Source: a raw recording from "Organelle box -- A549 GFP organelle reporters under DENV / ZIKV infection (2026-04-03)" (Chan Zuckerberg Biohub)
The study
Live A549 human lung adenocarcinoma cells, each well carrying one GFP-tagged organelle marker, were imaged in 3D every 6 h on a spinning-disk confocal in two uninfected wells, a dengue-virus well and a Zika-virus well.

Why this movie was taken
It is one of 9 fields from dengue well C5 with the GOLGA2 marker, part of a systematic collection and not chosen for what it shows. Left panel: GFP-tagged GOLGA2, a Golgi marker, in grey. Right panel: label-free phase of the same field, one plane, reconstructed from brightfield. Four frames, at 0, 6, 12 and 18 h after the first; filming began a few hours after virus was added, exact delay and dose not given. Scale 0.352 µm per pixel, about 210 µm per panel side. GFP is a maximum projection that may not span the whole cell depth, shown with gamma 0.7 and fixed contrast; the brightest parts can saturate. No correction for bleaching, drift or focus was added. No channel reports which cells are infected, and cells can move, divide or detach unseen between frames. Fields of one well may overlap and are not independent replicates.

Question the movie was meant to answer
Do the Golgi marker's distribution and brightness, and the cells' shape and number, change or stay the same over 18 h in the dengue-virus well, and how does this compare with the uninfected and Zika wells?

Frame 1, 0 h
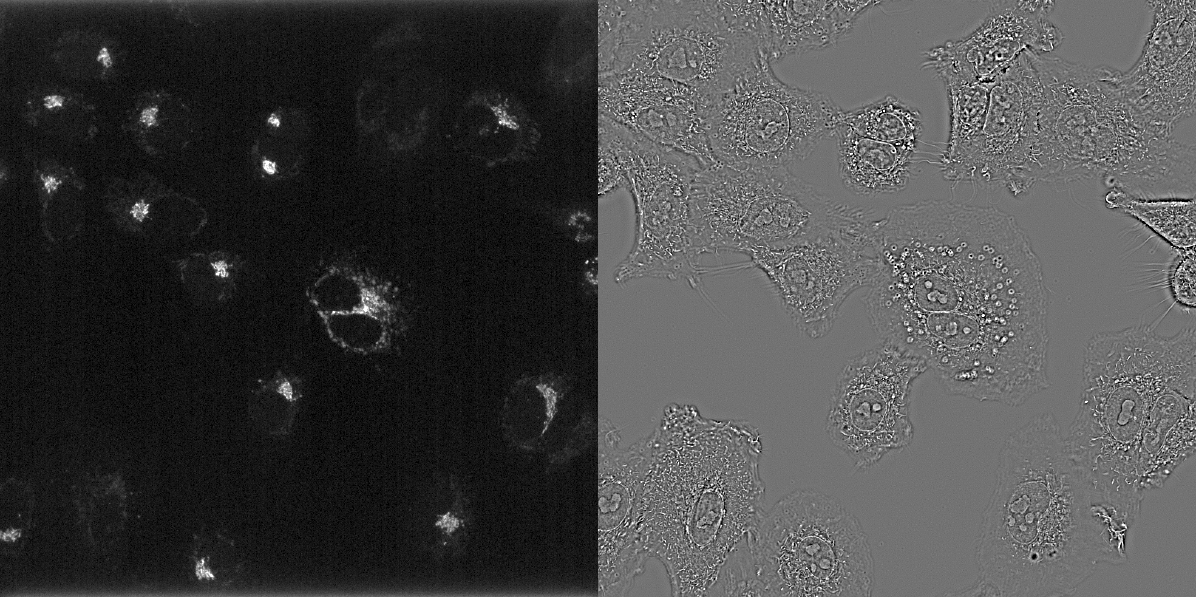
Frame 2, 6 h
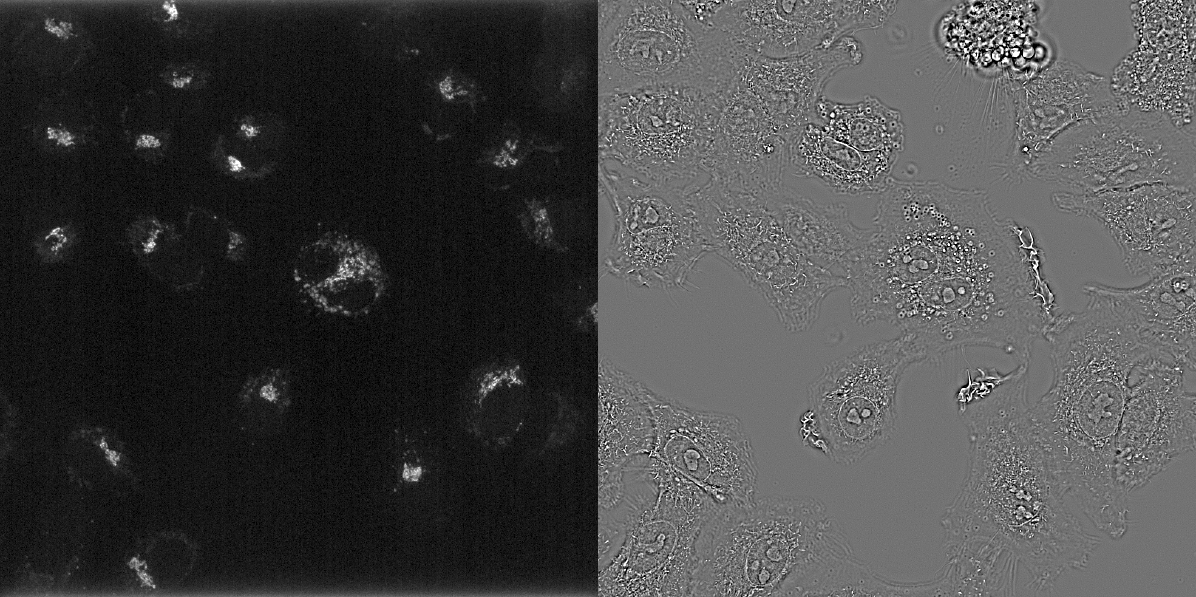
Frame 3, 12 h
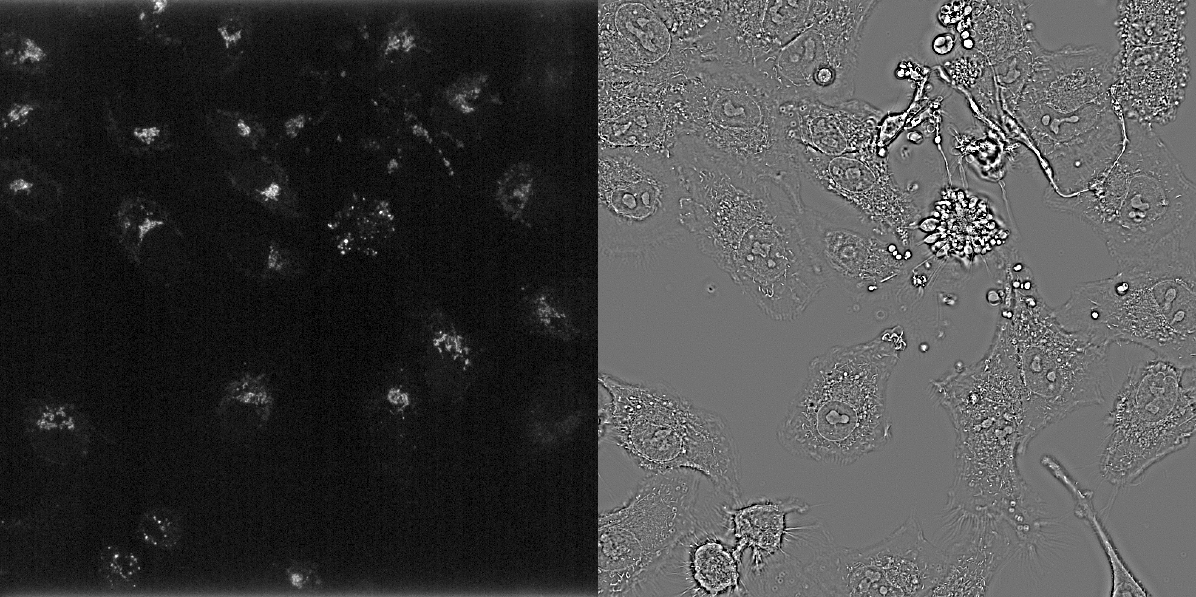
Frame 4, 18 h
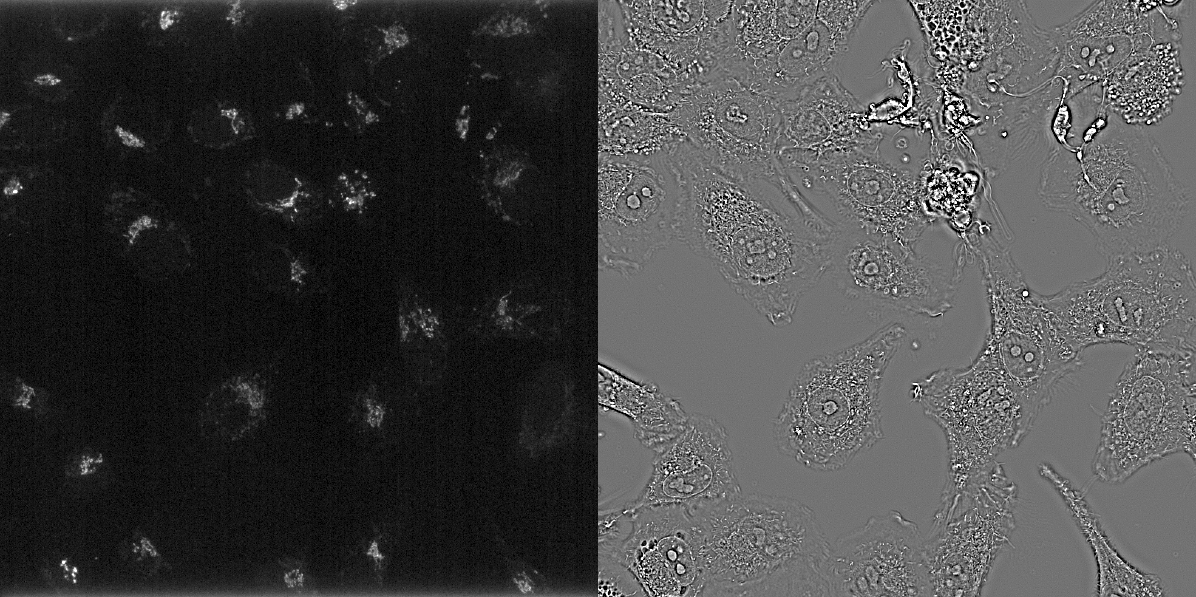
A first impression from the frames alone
GOLGA2 lines both nuclei and the cleft between them, then turns beaded before the cell collapses. Frames: at 0 h thin, nearly continuous GOLGA2 lines follow both nuclei and the cleft between them, joined to a mesh on one side. At 6 h these lines are more beaded but the mesh persists. At 12 h the cell is a blebbed mass with scattered puncta. Inference: the perinuclear Golgi may have begun to break up before visible death, and its wrapped layout differs from the compact clusters of neighbours. It could reflect two centrosomes or failed cytokinesis, marker on the nuclear envelope or ER, or virus-altered ER and Golgi. This is one cell, and 6 h gaps hide the order of events.

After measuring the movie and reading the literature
Golgi wraps both nuclei in one large cell
In one large two-nucleus cell in a dengue-virus well, the Golgi was stretched almost completely around both nuclei, and six hours later the wrap was less complete; the cell may then have died, but this is one cell, neither infection nor cause could be tested, and Golgi stretching along the nucleus is already known.

What could not be tested comes first. There is no infection marker, centrosome, lamin or ER stain, z-stack, or frame between 6 and 12 h, so neither a dengue cause, the nature of the wrap, nor the order of events can be settled.

What is seen is one cell. At 0 h a large, flat cell with two abutting nuclei has GOLGA2 running round both nuclei and along the cleft, joined to a mesh on one side. Signal covers 86% and 93% of the two rims, against about 24% by chance. Its Golgi is the most spread in its frame.

The same measure on comparison cells went against my first view that the layout is shared. In one surviving uninfected giant binucleate cell the rim coverage is 18-23%, at chance, although a faint beaded outline is visible. Three uninfected single-nucleus cells chosen as ring-like reach 26-49%, and three from another dengue field 46-59%. So partial rings occur without virus, but none of seven comparison cells is as complete. Two nuclei alone do not explain it.

At 6 h the wrap is less complete: 61% and 82%, with one 15.5 µm gap. This survives shifting the outlines. The beading is weak: texture rises 13%, neighbours do not change, and a 0.5 px blur removes most of the rise; the Golgi remains one main piece. A maximum projection that misses part of the depth, with a small local height change, could produce the beading and perhaps some rim loss.

At 12 h a blebbed, punctate mass lies 22 µm away, with debris over the old footprint. It may be the same cell. Against this, its GFP is a quarter of the earlier value, while blebbed masses are generally no dimmer than other cells, and a different blebbed mass was present at 6 h. I give identity about 65% and Golgi breakup before death about 25%. Round vesicles or droplets were present from frame 1, so stress cannot be dated from the Golgi.

The nearest paper I opened shows the Golgi extending along the nuclear envelope in S phase and encircling the nucleus in G2. That this cell was in such a state is inference. Flavivirus dispersal of GM130 and Golgi disassembly in apoptosis are also known. What is left as new is a near-complete wrap of two nuclei in one cell: a striking example, not a demonstrated effect. Texture rises in one other dengue and one Zika field more than in three uninfected fields, but hardly among neighbours here.

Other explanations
1. Dengue remodelling in this cell (about 25% as a contributor; untestable here). For: neighbour texture rises in 1 of 1 other dengue field (0.218 to 0.267) and 1 of 1 Zika field (0.208 to 0.252), against 0.202 to 0.209, 0.203 to 0.225 and 0.201 to 0.221 in 3 uninfected fields; all three more complete single-nucleus rings but one are from DENV_5, though cells were picked by eye. Against: neighbours in this field barely change (0.213 to 0.224); layout is present at frame 1.
2. Tag on nuclear envelope or ER (about 15%, raised because no comparison cell is so complete). For: thin, even line. Against: beads, gaps, signal just outside the rim joined to the mesh; little signal in the wide lamella.
3. Height change causing the 6 h change (about 45% for beading, 25% for rim loss). For: equals a 0.5 px blur; maximum projection may not span the cell. Against: neighbours unchanged; a 15.5 µm gap.
4. Two nuclei alone give this layout (about 15%). Against: the uninfected binucleate cell is at chance; two paired-nucleus cells or abutting pairs have two compact Golgi bodies.
5. A different cell became the 12 h mass (about 35%).

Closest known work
NEAREST: PMC7290758 (opened, passages). Golgi is compact in G1, extends along the nuclear envelope in S and largely encircles the nucleus in G2. Same: encircling perinuclear Golgi. Left as new: a near-complete wrap of two nuclei and their cleft in one A549 cell, with partial loss over 6 h; the passages returned do not mention binucleate cells, virus or death.
PMC8648732 (opened, passages): dengue and Zika disperse or expand GM130 (GOLGA2) signal in BHK-21, Vero and mosquito cells. Differs: diffuse cytoplasmic signal, other cells.
PMC4635215 (opened, passages): review; Golgi disassembles in stress and completely in apoptosis. Differs: no wrap of two nuclei.
PMC10941482 (not opened, abstract opening): forced mitosis with an intact Golgi ribbon gives binucleate cells; later Golgi layout not described there.
PMC2788420, PMC2676252, PMC3246457 (not opened, abstracts): centrosome proteins move to the nuclear surface in muscle cells, with Golgi reorganisation in the last; another cell type.

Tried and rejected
Automatic ellipse fitting drifted off the nuclei at 6 h and was replaced by hand outlines. Rim CV gave no consistent beading signal (upper 0.66 to 0.88, lower 0.60 to 0.62). Phase-correlation drift unusable. Field Rg trends are confounded by density: uninfected medians range 2.3-4.6 µm. Falling GFP per cell occurs in uninfected fields too. My earlier suggestion that the uninfected binucleate cell shares the wrap was narrowed after its rim coverage proved to be at chance. The idea that dead masses are simply dim was tested and not supported: 12 h mass 121 against 92 for other cells; DENV_5 masses 74 against 115 and 161 against 100; ZIKV_2 masses 89 and 151 against 58. Folders other3 and other10 were already in /data; I did not open those movies and left them unused to stay within the five-movie limit.

